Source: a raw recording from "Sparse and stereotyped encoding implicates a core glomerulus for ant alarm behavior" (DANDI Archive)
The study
The authors image odour-evoked calcium responses in the antennal lobe, the brain's first smell centre, of living clonal raider ants (Ooceraea biroi). They ask how alarm pheromones are represented across glomeruli and how alike this is between individuals.

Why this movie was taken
It is one of many recordings, from the unilateral alarm pheromone set; others use other pheromones, general odorants or paraffin oil (negative control), in several ants. Here a worker 92-99 days into adulthood receives the alarm pheromone 4-methyl-3-hexanol (12%) from 2.3 to 7.3 s. Olfactory sensory neurons express GCaMP6s (ObirOrco-QF2, 15xQUAS-GCaMP6s); their axons end in glomeruli, which brighten as calcium rises. Two-photon imaging of the right lobe; up lateral, right anterior, though the picture may be rotated or mirrored. Left panel: fluorescence, fixed contrast, dim planes brightened. Right panel: largest dF/F among planes against the first two volumes, black 0% or less, white +150%; falls are not shown, and movement or depth drift can cause speckle, patches or bright edges. Maximum projection of 8 of 33 planes (35-140 µm deep, 15 µm apart), so depth is lost. Sideways shifts were corrected; bleaching was not. 40 frames, about 1.2 s apart, 0-47.18 s; 0.385 µm per pixel.

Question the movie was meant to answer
Does fluorescence in the antennal lobe change around the odour pulse, and if so where, when and for how long?

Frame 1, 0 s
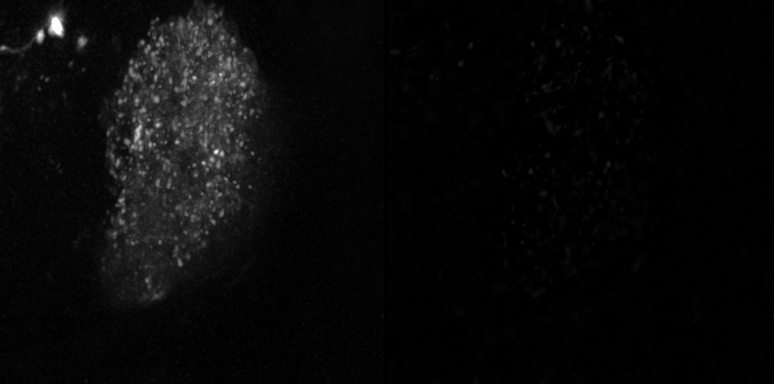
The antennal lobe is at rest, before any odour arrives. It is where olfactory sensory neurons carry signals from the antenna into the brain. Each neuron generally expresses one main odorant receptor with the co-receptor Orco, and axons sharing a receptor converge on the same glomerulus, where they contact projection neurons and local interneurons. Clonal raider ants have roughly 500 glomeruli, reflecting an expanded receptor family. When an odour opens the receptor channels, the axons fire and calcium enters their terminals. GCaMP6s reports this presynaptic input, not the lobe's output, and its slow kinetics outlast the spikes.

The axons fill an elongated lobe with diffuse resting fluorescence, studded with bright puncta that may be axonal swellings or autofluorescent granules. Individual glomeruli cannot be separated in this depth-collapsed view. The intense bodies and thin process outside the lobe might be other labelled cells, but their identity is unclear.

The dF/F map is almost dark, with only faint specks, probably noise or slight movement. Because this volume helps set the baseline, that darkness cannot rule out steady spontaneous activity. The coming 4-methyl-3-hexanol pulse tests whether this alarm pheromone recruits a few glomeruli or much of the lobe, and how long their input lasts.

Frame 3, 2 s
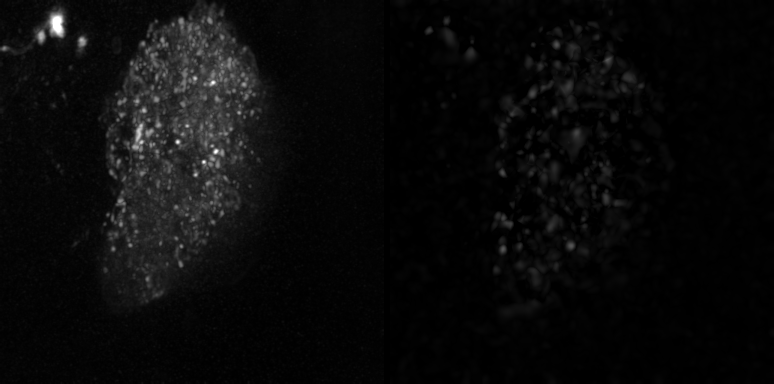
The antennal lobe shows no clear odour response yet. Its axons keep much the same resting fluorescence, while the dF/F map gains weak, scattered speckle across the lobe. The speckle follows puncta and one margin, and also appears at the labelled bodies outside the lobe. Olfactory input would more likely fill whole glomeruli, so a slight shift of the brain in depth is the likelier cause. Puncta growing brighter or dimmer beside unchanged neighbours fit this. This is also the first volume outside the baseline pair, so any displacement now stands out more.

The pulse is only just beginning at about 2.3 s. Odour must still reach the antenna and open receptor channels, and axonal calcium must then build up enough for GCaMP6s to report it. One faint, broader patch in the mid-lobe could be early glomerular input, but it is no stronger than the speckle. It would need to strengthen and persist during the pulse to count as a response.

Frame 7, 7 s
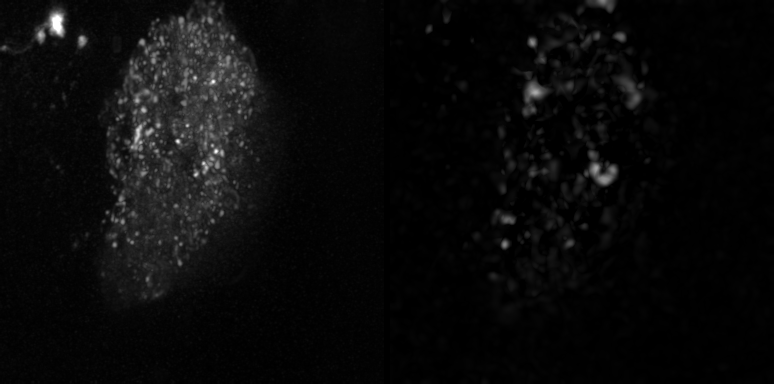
A few small regions of the antennal lobe now appear to receive odour-driven input, just as the pulse ends. Through most of the pulse the dF/F map held only fluctuating speckle. Then, within about one volume, a crescent brightened in the mid-lobe, along with a compact patch near each flank. Their roughly glomerular size, sudden joint onset and contrast with quiet neighbours suggest calcium entering the terminals of a few receptor types, while most of the lobe stays near baseline. The labelled bodies outside the lobe did not brighten with them, which argues against whole-brain movement, though local depth drift remains possible.

In other Hymenoptera, sensory axons often end in a glomerulus's outer rind, which could explain the crescent. Receptor transduction is far faster than this delay of about 5 s, so slow odour delivery is the likelier cause. The faint mid-lobe patch noted earlier never strengthened and has now faded, so it was probably not early input. Persistence in the next volumes would confirm the response.

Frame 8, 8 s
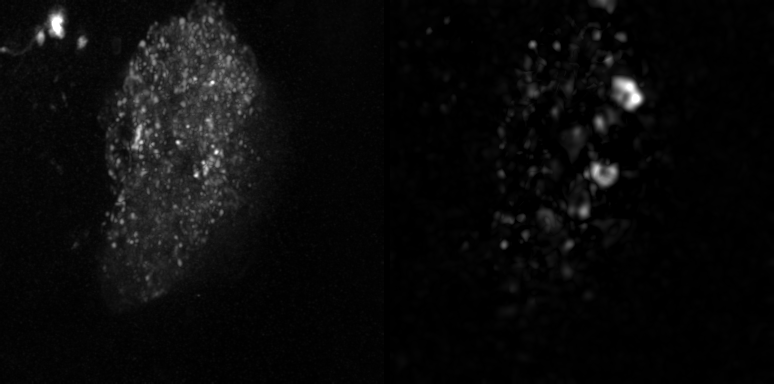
The odour response is now clear: olfactory sensory axons are driving strong calcium entry into a few glomeruli, and it is still growing about a second after the pulse ended. The patch on the flank facing away from the labelled bodies has risen from a faint smear to about +95% on average, with its brightest parts already at the map's ceiling, while the mid-lobe crescent persists and brightens into a nearly closed ring. Both have dimmer centres, consistent with axons ending in a glomerular rind, although the flank patch could also be two touching glomeruli.

Weaker compact or ring-like patches have appeared near these two, perhaps less sensitive receptor types joining later. The opposite-flank patch drops to about a third of its 7 s level. Brief movement could have produced it, but a change in depth could equally hide real input now; in another, stiller ant given this odour, a similarly placed site rises together with the strong flank site, so it remains a candidate. Speckle barely changes while the response grows, so drift alone would not easily explain such strong, glomerulus-sized signals. The continued rise probably reflects lingering odour, with GCaMP6s kinetics adding some lag. Most of the lobe stays near baseline, so recruitment looks sparse.

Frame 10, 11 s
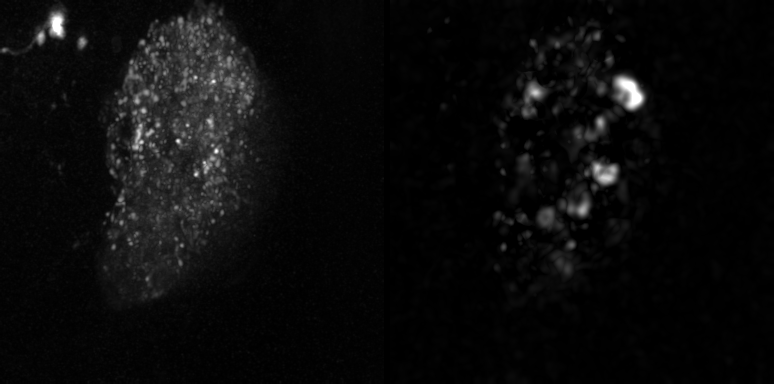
The sensory axons are still driving calcium into the same few glomeruli about 3.5 s after the pulse ended. The strongest flank patch grew brighter until much of it reached the map's +150% ceiling, and over the last two volumes its mean levels off near +110%, though the ceiling hides its true peak. It now forms a continuous curved band around a dimmer notch, which favours one rind-innervated glomerulus over two but does not settle it. The mid-lobe ring still rises a little, and the weaker ring and round patch beside it have grown by more than half since 8 s, so the weaker inputs are catching up late. GCaMP6s decays slowly, but lag alone would not easily sustain a rise this long, so lingering odour or prolonged receptor firing is likely.

The patch on the flank facing the labelled bodies, the same site that flickered at 7 s, strengthens again over two volumes to nearly +60%. It may carry a real input that a depth shift hid at 8 s. Surrounding speckle shifts too, so local drift remains possible, but the outside bodies stay dark and recruitment still looks sparse.

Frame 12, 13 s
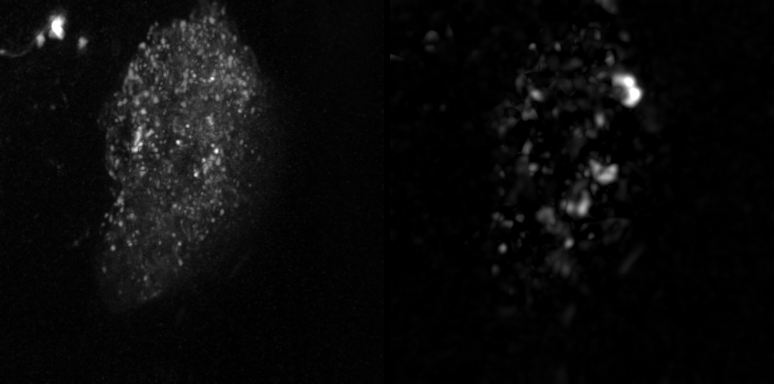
The sensory axons' calcium response in the strongest glomerulus has passed its visible peak and begins a slow decline, though it is still strong about 6 s after the pulse. In the strongest flank glomerulus the area at the +150% ceiling about halves at 12 s and stays below its maximum at 13 s, while the mid-lobe ring holds at 12 s and then loses about a quarter. This probably means that receptor drive is falling as odour clears, so calcium extrusion now outpaces entry. GCaMP6s unbinding calcium slowly would soften the decline.

The weaker ring is almost closed at 12 s, supporting rind innervation, and is at its brightest at 13 s, so its input may run later than the others. It and the round patch look distorted by 13 s, however. Faint signal then also appears around the labelled bodies and beyond the lobe, so movement probably contributes to the latest dimming and shape changes. The strongest patch now splits more clearly into two lobes, which reopens the two-glomeruli reading without settling it.

The patch on the flank facing the labelled bodies fades over both volumes to about half its 11 s level. A brief, weak input or drift could explain it, so its recruitment remains unproven.

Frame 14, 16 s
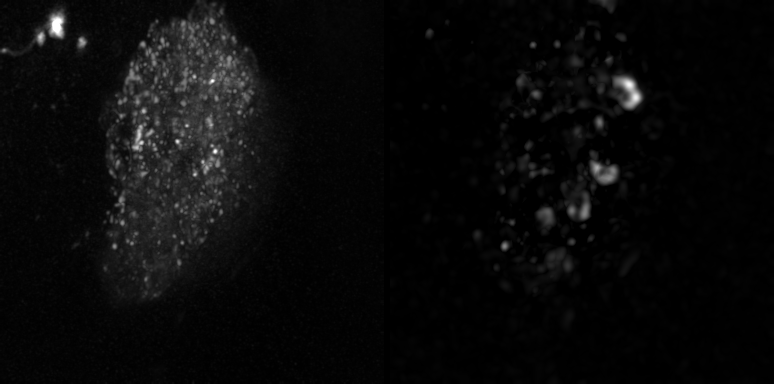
The sensory axons in the same few glomeruli still hold raised calcium almost 9 s after the pulse, and it is falling only slowly. Between 13 and 16 s the strongest flank glomerulus loses about a quarter of its signal, so that no part stays at the +150% ceiling, and the weaker ring loses about a third. The mid-lobe crescent dims slightly and the round patch hardly changes. GCaMP6s usually decays within a few seconds, so such a slow decline suggests that receptors are still being driven, probably by residual odour on the antenna or in the air stream.

At 15 s the patch on the flank facing the labelled bodies flares together with speckle across the lobe and signal near the bodies themselves, and all of it collapses by 16 s. Shared timing across unrelated structures points to brain movement, so this flare is not a new input, although movement at this site does not exclude odour-driven calcium beneath it. The responding glomeruli survive the disturbance and regain cleaner outlines, which strengthens the case for real input. The strongest patch is again a continuous band around a dim centre, favouring one rind-innervated glomerulus.

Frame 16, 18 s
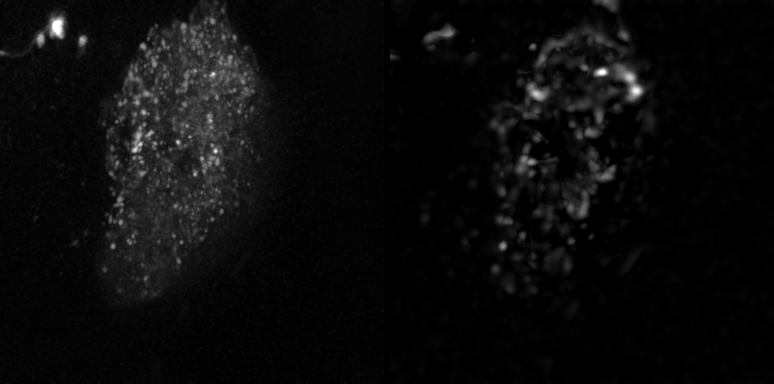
The sensory axons in the responding glomeruli probably still hold raised calcium about 10 s after the pulse, but the brain then moves and hides the time course. At 17 s the strongest flank glomerulus, the mid-lobe crescent and the weaker ring keep nearly the same shape and strength, so the slow decline seems to continue.

By 18 s the crescent has shrunk to a fragment, the round patch is nearly lost and the strongest glomerulus is broken into spots. Calcium clearance would dim a glomerulus more evenly. Instead, signal appears together along the lobe's margin at the end nearer the labelled bodies, in scattered puncta and at the labelled bodies outside, as expected if the tissue shifts in depth. The new intense spot beside the strongest glomerulus is therefore more likely a displaced punctum than a recruit. The patch on the flank facing the bodies flares again too, so any odour-driven calcium there cannot be separated from movement. Muscle contraction or gut movement may be tugging the brain; whether the odour provoked it cannot be told.

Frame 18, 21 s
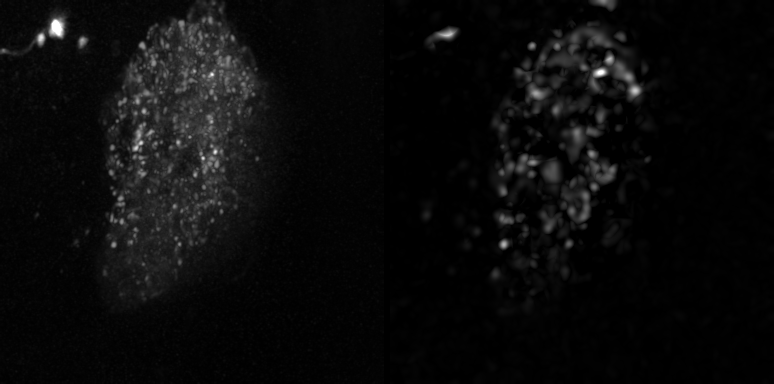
Sensory axons in a few glomeruli probably still hold some calcium about 13 s after the pulse, but the brain has not settled, so clearance cannot be separated from displacement. The strongest flank glomerulus partly regains its curved outline at 19 s, then dims to one spot and a faint band by 21 s. Falling receptor drive would explain this, but so would a shift in depth. The weaker ring, with its dim centre, persists throughout. The round patch does not recover its shape: irregular fragments lie in its place. A smooth oval patch emerges over both volumes about 19 µm away, toward the labelled-body end, at a site that was quiet while the odour response grew, so it is not a returning glomerulus.

The intense spot beside the strongest glomerulus almost vanishes at 19 s and reappears at 21 s, supporting a displaced punctum. The flank patch facing the labelled bodies flares and fades again, while those bodies stay bright in dF/F. A faint wedge in the mid-lobe reappears among widespread speckle. It has the shape and place of the patch seen at 2-6 s, before any odour response, so it and the oval are more likely products of displacement than recruits.

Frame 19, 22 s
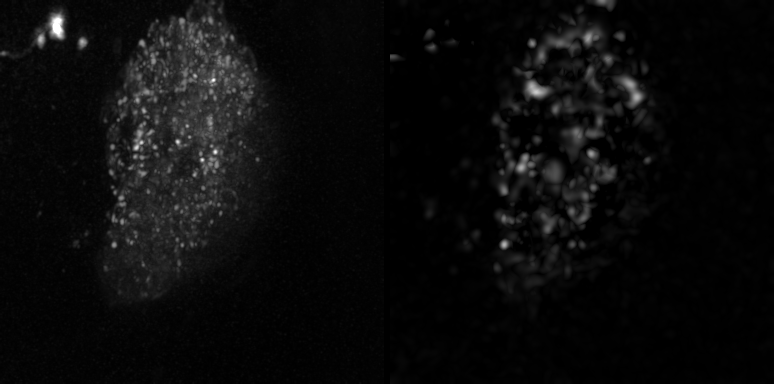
Sensory axons in the strongest flank glomerulus probably still hold raised calcium about 15 s after the pulse. Its curved band, reduced to a spot and faint smear at 21 s, brightens again now. With no new odour pulse, the simplest reading is that the tissue has moved partly back into the sampled planes, so displacement rather than clearance caused much of the earlier dimming. The intense spot beside it has vanished again and the labelled bodies' dF/F has collapsed to specks, which also fits a shift in position.

The oval patch holds steady, while the weaker ring breaks up and fades modestly, through falling input or motion. The mid-lobe wedge persists with little change. Because both were absent or weak while the odour response was strongest, a lasting displacement explains them better than late input.

The patch on the flank facing the bodies brightens as those bodies darken. The two therefore do not always flare together, so movement of the outside bodies is a poor guide to this site. Its repeated flickering still favours local movement as the cause of these swings, with real input underneath left open.

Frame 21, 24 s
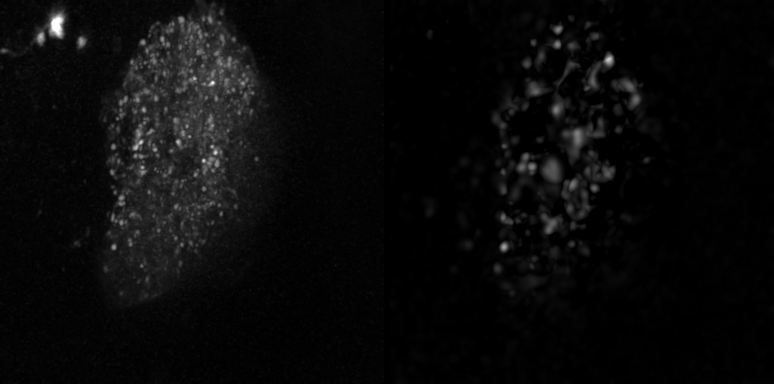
The sensory axons of the strongest flank glomerulus are probably losing calcium nearly 17 s after the pulse, as its curved band halves over both volumes to a weak, broken arc. The labelled bodies outside are now almost dark in dF/F, so this fall looks more like real clearance than the earlier abrupt losses, though a changed depth could also cause it.

The weaker ring regains a nearly closed outline around its dim centre, so its breakup at 22 s was probably motion rather than falling input. The oval patch and mid-lobe wedge strengthen slightly at 23 s and then hold. A lasting offset from the baseline position would keep them bright, and the brain's resting pattern is indeed still far from its baseline appearance. Slowly clearing calcium is a weaker explanation, since neither grew with the odour response.

The flank patch facing the bodies holds, then drops sharply by 24 s. A sharp spot and thin strand also emerge nearby; neither looks glomerular, so local displacement probably continues.

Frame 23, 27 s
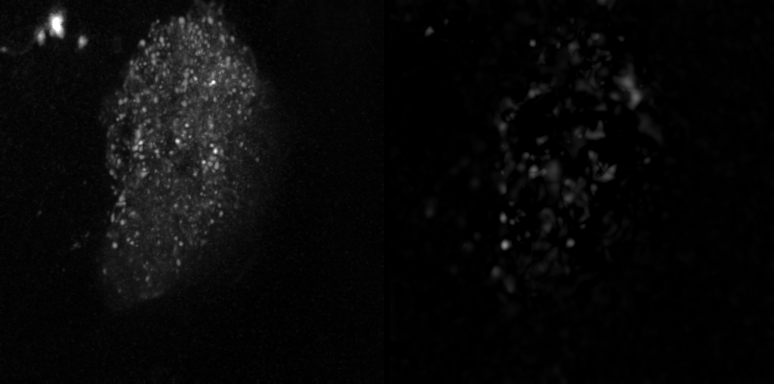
Sensory axons in the strongest flank glomerulus probably still hold some calcium almost 20 s after the pulse. Its curved band brightens at 25 s with no new odour, so I gave too much weight to clearance at 24 s; a changed depth probably caused much of that dimming. By 27 s the band is weaker and distorted but still stands out, while a faint wedge appears just beyond it at the lobe's edge, probably from displacement.

The mid-lobe wedge and oval patch hold through 25 s, then both fade sharply within one volume as the weaker ring breaks up and the sharp spot and thin strand vanish. Glomeruli with separate receptor inputs would not be expected to clear calcium so abruptly in step with non-glomerular structures, so the brain has probably shifted again, nearer its baseline position; its resting pattern now resembles the baseline more closely than at any time since 17 s. That makes the mid-lobe wedge and the oval likely drift artefacts. The weaker ring leaves faint remnants, compatible with a little residual calcium, but its true decay cannot be read here.

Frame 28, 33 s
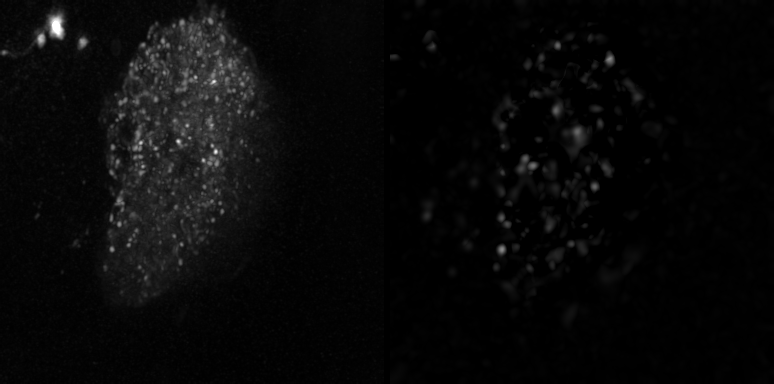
The sensory axons have probably lost most of their odour-driven calcium by about 24 s after the pulse. The best evidence is at 31 s, when almost all lobe speckle vanishes for one volume and the resting pattern resembles the baseline more closely than at any time since 12 s, so the brain has briefly returned close to its baseline position. There the strongest flank glomerulus, still a curved band at 29 s, is barely visible, and the mid-lobe crescent, the weaker ring and the site of the round patch are nearly dark. The match is imperfect, since the labelled bodies outside show faint dF/F, and bleaching could also hide a small residue.

By 33 s the speckle returns, but the flank band regains only a faint arc, which favours real clearance as odour drive ends. The mid-lobe wedge, by contrast, reappears at 28 s, vanishes with the puncta at 31 s and returns with them at 33 s. Axonal calcium would be unlikely to switch in step with puncta across the lobe, so this supports a drift artefact. The oval patch weakens with it. Probably the brain is moving between a few depths, and no new glomerulus is convincingly recruited.

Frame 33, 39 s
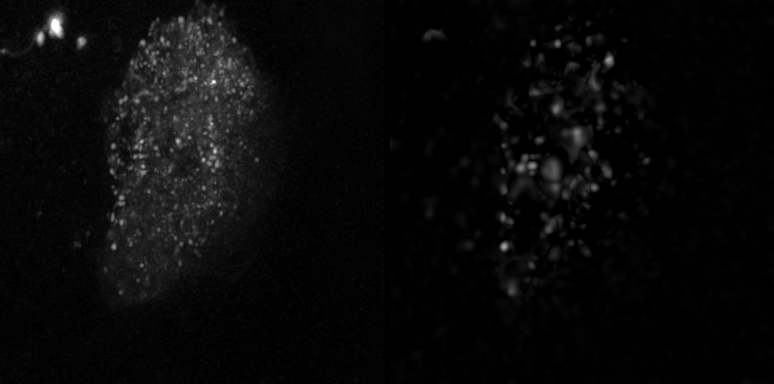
The lobe shows no sign of a second odour response; its sensory axons are probably near rest while the brain keeps moving between depths. The oval patch beside the wedge, almost gone at 34 s, returns at 35 s, strengthens at 36 s, weakens at 38 s and returns at 39 s. It looks glomerular, but the mid-lobe wedge and many puncta weaken and recover with it. Calcium released and cleared in separate receptor types would hardly keep such time, especially without new odour, so changing depth is likelier. A crescent along one labelled body outside the lobe, an edge effect typical of displacement, supports this.

At the strongest flank glomerulus only faint, shapeless patches come and go from 34 to 39 s, averaging a few percent and no stronger than the surrounding speckle. This is roughly a twentieth of its peak, about 27-31 s after the pulse, which favours an input that has ended or nearly so. A small residue could still be hidden by bleaching or a changed depth.

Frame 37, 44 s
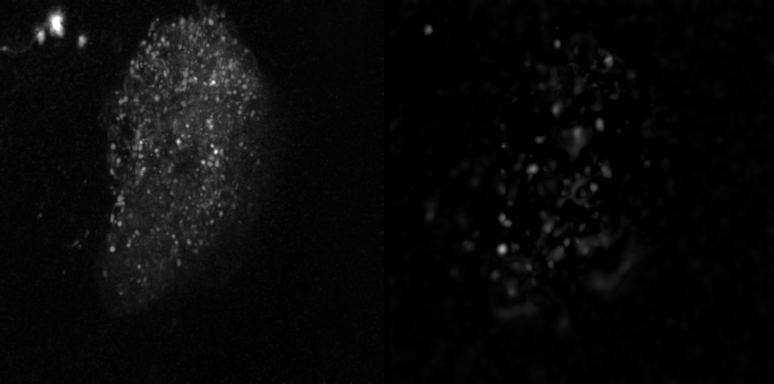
The sensory axons show no renewed odour response about 36 s after the pulse, and nothing like the strongest flank glomerulus's intense curved band returns. The brain still appears to be shifting. The oval patch dims at 40 s, holds a weaker level to 42 s, then vanishes by 44 s together with a forked patch beside it. Several puncta rearrange in the same volume, and broad faint smears appear along the lobe's margin at the end away from the labelled bodies. Calcium clearance would not create new edges, so changing depth or tissue deformation is likelier. The crescent along one outside body shrinks to a spot at 41 s, so the tissue does not move as one rigid block.

The mid-lobe wedge loses about a third between 40 and 44 s but stays visible while the oval disappears, so the two are not tied to exactly the same displacement. The wedge was also visible at 2-6 s, before the odour response, so a lasting offset at its depth explains it better than slow, odour-driven calcium.

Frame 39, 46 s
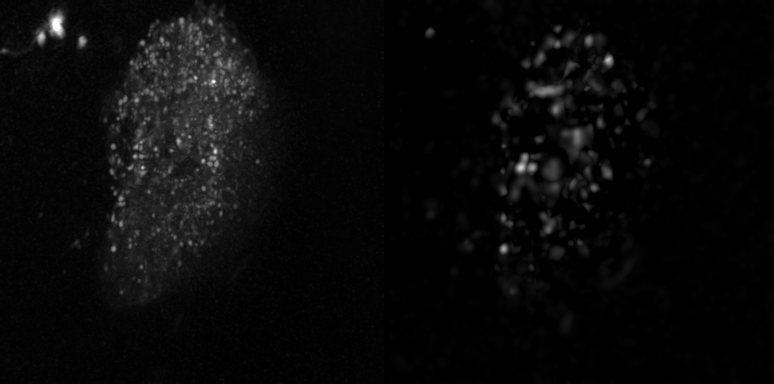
The sensory axons show no sign of a new odour response about 39 s after the pulse, while the lobe seems to shift back toward its position before 44 s. The oval patch returns at 45 s in its earlier place, as the broad smears along the far margin fade, and the forked patch beside it becomes clear again by 46 s. This exchange is better explained by one brief change in depth or shape at 44 s than by calcium clearing and re-entering separate glomeruli.

A short bar brightens within one volume at 46 s, overlapping the flickering patch on the flank facing the labelled bodies, together with a tight cluster of puncta on the same flank and denser speckle across the lobe. A fainter bar lay there at 30 s. All this fits displaced structures better than new input. The mid-lobe wedge strengthens as the speckle does, which again points to displacement.

The strongest flank glomerulus's intense band has not returned, which supports a sparse response that peaked several seconds after the pulse and mostly ended, with its exact duration hidden by movement.

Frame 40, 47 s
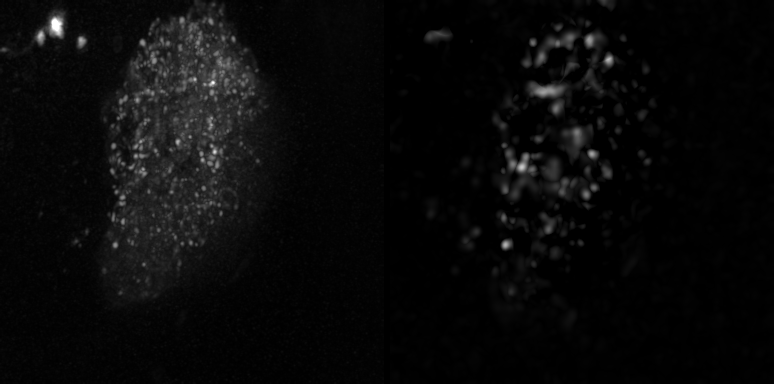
The sensory axons end the recording without a renewed odour response, about 40 s after the pulse, and the brain is still off its baseline position. The wedge, oval and forked patches keep their places with little change. The bar on the flank facing the labelled bodies holds for a second volume and brightens slightly, so it was not a one-volume flicker. However, one punctum in the flank cluster dims as neighbours appear, and one labelled body outside gains a broader smear. Such mixed changes in non-glomerular structures fit a small further displacement better than new receptor input.

No curved band marks the strongest flank glomerulus, so its odour-driven calcium has probably largely cleared. Overall, the lobe answered this alarm pheromone with a sparse presynaptic response, appearing around 7 s, peaking near 10-11 s in the strongest site and mostly fading by about 31 s. Movement leaves that endpoint uncertain. The wedge is probably not part of it, because it was already visible before the response began. Whether the flank facing the bodies also received input stays open. One trial cannot show whether other ants use the same glomeruli.

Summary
Olfactory sensory neurons carry odour signals from the antenna to glomeruli, where axons sharing a receptor generally converge. GCaMP6s in these axons reports presynaptic calcium, so the movie shows input to the lobe, not its output. At 0-6 s the lobe is near baseline, with only speckle. At about 7 s, as the pulse ends, a mid-lobe crescent and patches on both flanks brighten. By 8 s the crescent and the flank site facing away from the labelled bodies are strong; the latter peaks at 10-11 s, with much of it at the +150% ceiling. A weaker ring and round patch join nearby, while most of the lobe stays quiet. Calcium then declines slowly through 17 s, probably because lingering odour keeps driving receptors. From about 18 s, movement repeatedly distorts the map. The flank band comes and goes and is barely visible at 31 s, when the brain is briefly close to its baseline position; afterwards it regains only a faint arc at 33 s and then sinks into the speckle. Wedge, oval and bar-shaped patches later appear among shifting puncta. The wedge was already visible at 2-6 s, before the response, and the oval is not the earlier round patch, so most of these are probably displacement. No second odour response is evident by 47 s.

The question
The movie answers this partly. Fluorescence clearly rises around the end of the odour pulse in a few glomerulus-sized regions: one strong site on the flank facing away from the labelled bodies, a mid-lobe ring and probably two weaker neighbours. The patch on the opposite flank is a candidate too, but here it flickers with movement. The 7-11 s frames show onset and growth, and those at 13-17 s show persistence and slow decline: the strong site falls to about 60% of its peak by 17 s. The response therefore lasts at least 10 s. Its end is uncertain: the flank site has mostly faded by about 31 s, but movement, uncorrected bleaching and a two-volume baseline hide the true decay. The map's ceiling hides the peak, and falls are not shown. In companion recordings, the same odour given again to this ant lights similarly placed sites after a similar delay, and in a stiller ant a matching flank site is back near baseline by about 21 s. In this ant 4-methyl-3-heptanone leaves the strong flank site silent, as reported for an alcohol-responsive alarm glomerulus (PMC11265976), though that identity is a guess. No paraffin oil trial was compared.

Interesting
1. Calcium appears about 5 s after nominal odour onset and keeps rising until about 3 s after offset. Slow delivery and lingering odour are likely: a closely related olfactometer had a 3 s delay (PMC11265976). Prolonged receptor firing is possible. I am confident of the timing, not its cause. Measuring odour at the antenna with a photoionisation detector while recording sensilla electrically would separate them.

2. Responding sites often look like rings or curved bands around dim centres. In hornets sensory axons end in the glomerulus's outer rim (PMC5469875), and in honeybees mainly in its outer regions (PMC4148592), leaving the core to other neurites. The flank site forms a closed ring when the odour is repeated in this ant, favouring one glomerulus over two. Confidence is moderate, because depth projection could join neighbours. Single-plane imaging with a synaptic counterstain would test this.

3. The sites do not start together. At 7 s the mid-lobe crescent is already at about 60% of its peak, the strong flank site at about 20%, and the weaker ring is near baseline and peaks last, at about 13 s. Receptor types might differ in sensitivity as odour builds up slowly. Confidence is low, since planes within one 1.2 s volume are scanned at different moments, and movement and the ceiling distort the comparison. Fast single-plane imaging at several concentrations, with a calcium-independent reference fluorophore to correct movement, would test it.

